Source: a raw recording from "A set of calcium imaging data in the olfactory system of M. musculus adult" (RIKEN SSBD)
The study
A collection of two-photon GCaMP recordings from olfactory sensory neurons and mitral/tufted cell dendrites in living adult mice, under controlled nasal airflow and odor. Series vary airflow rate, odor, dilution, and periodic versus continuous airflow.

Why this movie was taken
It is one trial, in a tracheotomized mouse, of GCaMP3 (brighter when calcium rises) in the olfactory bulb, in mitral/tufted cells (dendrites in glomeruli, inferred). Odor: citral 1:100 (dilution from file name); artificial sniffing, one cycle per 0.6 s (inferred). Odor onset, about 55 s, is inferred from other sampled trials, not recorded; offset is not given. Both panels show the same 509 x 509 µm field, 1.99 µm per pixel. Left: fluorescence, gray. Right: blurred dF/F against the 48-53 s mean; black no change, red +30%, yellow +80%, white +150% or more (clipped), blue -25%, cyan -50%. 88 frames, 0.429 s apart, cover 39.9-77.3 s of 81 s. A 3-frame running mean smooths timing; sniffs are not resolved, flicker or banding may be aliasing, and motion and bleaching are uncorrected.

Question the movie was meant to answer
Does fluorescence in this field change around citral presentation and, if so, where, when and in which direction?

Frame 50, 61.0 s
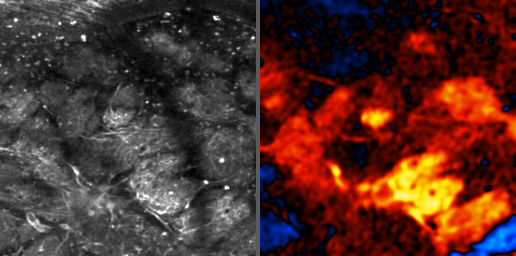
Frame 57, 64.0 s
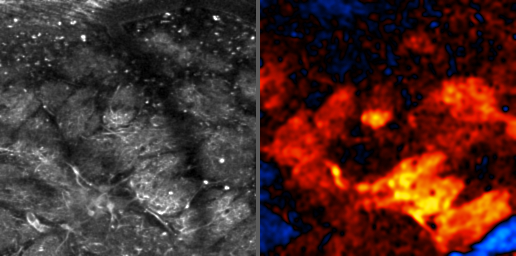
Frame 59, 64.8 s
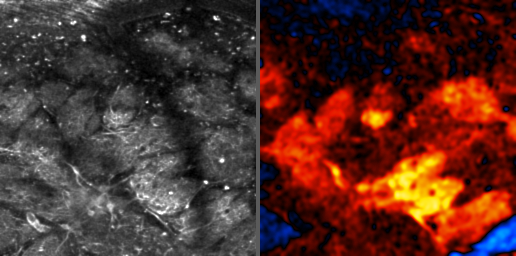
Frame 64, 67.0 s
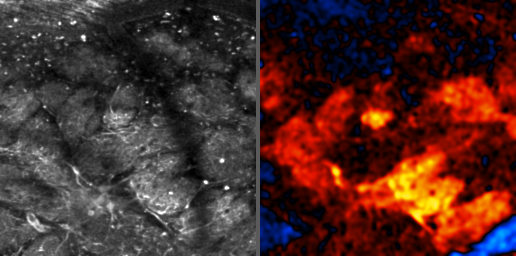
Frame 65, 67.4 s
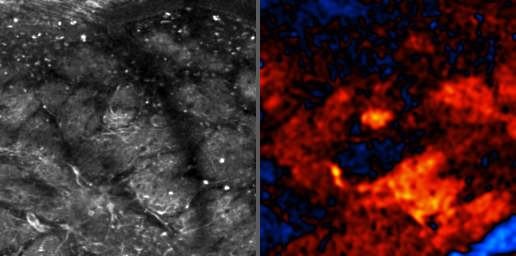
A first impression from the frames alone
A glomerulus silent at citral onset ramps slowly during odor, surges as its neighbours collapse, and stays active about 10 s. Frames: near baseline at onset, it climbs from about +5% (61 s) to +26% (67 s), then to about +63% within four frames of the collapse starting at 67.4 s, and is still near +44% at 77.3 s. The slow ramp, offset surge and long plateau in one glomerulus do not look like simple receptor-affinity recruitment. Established knowledge: GCaMP3 decays far faster than this plateau, and offset responses occur in bulb output. Inference: excitation may build over sniffs under lateral inhibition from citral-driven neighbours, and their collapse releases it. Late arrival of residual odor or a metabolite, or offset-sensitive receptors, are alternatives. The surge starts about one frame after the large glomerulus falls, which row timing may explain.

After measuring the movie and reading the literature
A glomerulus brightens when the smell stops
In one trial in one mouse, one of 17 measured patches of the smell centre barely reacted when citral arrived, crept up during the odor, jumped as its neighbours switched off, and was still bright nine seconds later.

One of 17 glomerulus-sized regions in this one trial does something different from the rest. No repeat, blank, varied odor duration, sensory-terminal image or calcium-independent channel was available, so its cause is untested and even the time of odor offset is inferred.

When citral arrives at about 55 s, most glomeruli light up and then adapt. The one cut by the right edge averages +4% over 55.8-58 s while its neighbour exceeds +140%. From about 60.5 s it climbs at 3.5% per second to +35%; no other region climbs faster than 0.8% per second. Then the driven glomeruli collapse, and it jumps to +79%, twice what its own ramp predicts (+82% against +40% at 69.1 s). It is still at +62% when the clip ends. The decoded dF/F panel shows the same course, smaller.

Lateral drift would change it by one to two percent, the internal pattern is kept at 1.9-fold gain, other tissue on that edge stays flat, and normalising by an inactive strip keeps the step. The running mean cannot produce a ramp or plateau this long. Against this, landmark correlation slips slightly after onset, a dark vessel inside the glomerulus brightens too, upper-right tissue was already raised at 39.9 s, and several other areas rise after odor. A slow focus or state change is therefore not fully excluded. The jump falls within about one frame of the collapse; order cannot be read.

The best description is a sustained OFF excitation after a weak, growing ON response. Each half is known: OFF-excited mitral/tufted glomeruli lasting seconds (PMC13066794), OFF responses in 2% of responding glomerular regions (PMC3578271), and slowly growing input to weakly driven glomeruli (PMC8059884). What remains is the two together in one glomerulus, in the passages I could read.

The reader's mechanism, lateral inhibition then release, is compatible but not shown. The glomerulus never dips below baseline, and the two clearly suppressed corners recover to only +7 and +2%. Sensory neurons unblocked by washout of citral would look the same. A nasal metabolite alone does not explain the step, and a valve-linked airflow change remains open. Fixed sniffing, if correctly inferred, argues against the sniff bursts that mimic OFF responses in awake mice.

The source paper was not found and may plot this field. The deciding test varies odor duration with blank closures while imaging terminals and dendrites together: a surge in terminals is peripheral; one in dendrites alone that GABA blockade removes is circuit release.

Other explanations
1) Sensory origin: receptors weakly activated and also blocked by citral, unblocked as it washes out (about 25%). For: ramp, step, plateau, no dip below baseline. Against: nothing direct; terminals not imaged. OSN antagonism is documented for mixtures (PMC7335155), not for this.
2) Nasal metabolite of citral (about 10% alone). For: nasal conversion of aldehydes (PMC13684750). Against: reported delays 50-200 ms, not 5 s; does not explain a step up when citral stops.
3) Focus change or haemodynamics (about 10%). For: landmark correlation falls slightly after onset; vessel hole brightens; no reference channel. Against: same pattern scaled 1.9-fold, confined, no step in landmarks.
4) Coincident spontaneous or state change (about 8%). For: single trial; other tissue rises after odor; upper-right tissue was already +13-20% at 39.9 s, so spontaneous activity or unsettled recording exists in this field; post-odor fluctuations correlate 0.65 with an inactive strip. Against: the largest jump of the record falls at the collapse.
5) Valve or airflow change at offset (about 10%). For: airflow is a dataset variable. Against: plateau outlasts a switch, ramp precedes it, no jump at onset.
6) Neighbour spill: rejected, neighbours fall while it rises. Sniff burst (PMC3610170): unlikely if sniffing is artificial as inferred.
Mechanism figures overlap with the descriptive probability and do not sum to 100%.

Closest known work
Nearest: PMC13066794 (opened): mitral/tufted glomerular dendrites in awake Thy1-GCaMP6f mice; separate ON and OFF glomeruli, OFF activity anticorrelated with ON, lasting several seconds; release from inhibition suggested. Same: compartment, offset excitation, plateau. Differs: awake, 5 s odors, not citral. Left as new, in passages read only: a slow rise during odor preceding the OFF surge in the same glomerulus.
PMC3578271 (opened): OFF responses in 3% of responding juxtaglomerular cells and 2% of 91 responding glomerular regions; latency follows stimulus duration. Differs: transient, other dyes, 2 s pulses.
PMC8059884 (opened): facilitating responses, including slowly increasing ones recruited in weakly responding glomeruli at high concentration, in glutamate, with M/T calcium patterns correlated. Same: the ramp. No OFF surge in passages read.
PMC3610170 (opened): sniff bursts at offset mimic responses.
PMC7335155 (opened): OSN antagonism. PMC13684750 (opened): metabolism delays of 50-200 ms.
PMC11908152 (opened): offset terms found nothing relevant.

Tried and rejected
Lateral movement; saturation; edge gain; neighbour spill; ramp without a step; colour scale (gray and decoded dF/F agree in shape); shared brightness change (normalising by an inactive strip keeps ramp and step).
Averaging and display: the 3-frame running mean can blur a step over about 1.3 s but cannot make a 6 s ramp or a 9 s plateau. Undersampling of 0.6 s sniffs at 0.429 s could add fast flicker, not this course. dF/F against 48-53 s sets size, not shape; a dim baseline inflates percentages. The clip ends at 77.3 of 81 s, so recovery is not seen, and the field edge cuts the glomerulus.
Inconclusive: puncta intensity as reference (too noisy); the decay constant of about 31 s (poorly constrained). My first colour decoding was replaced in a check. The last search failed for lack of quota.

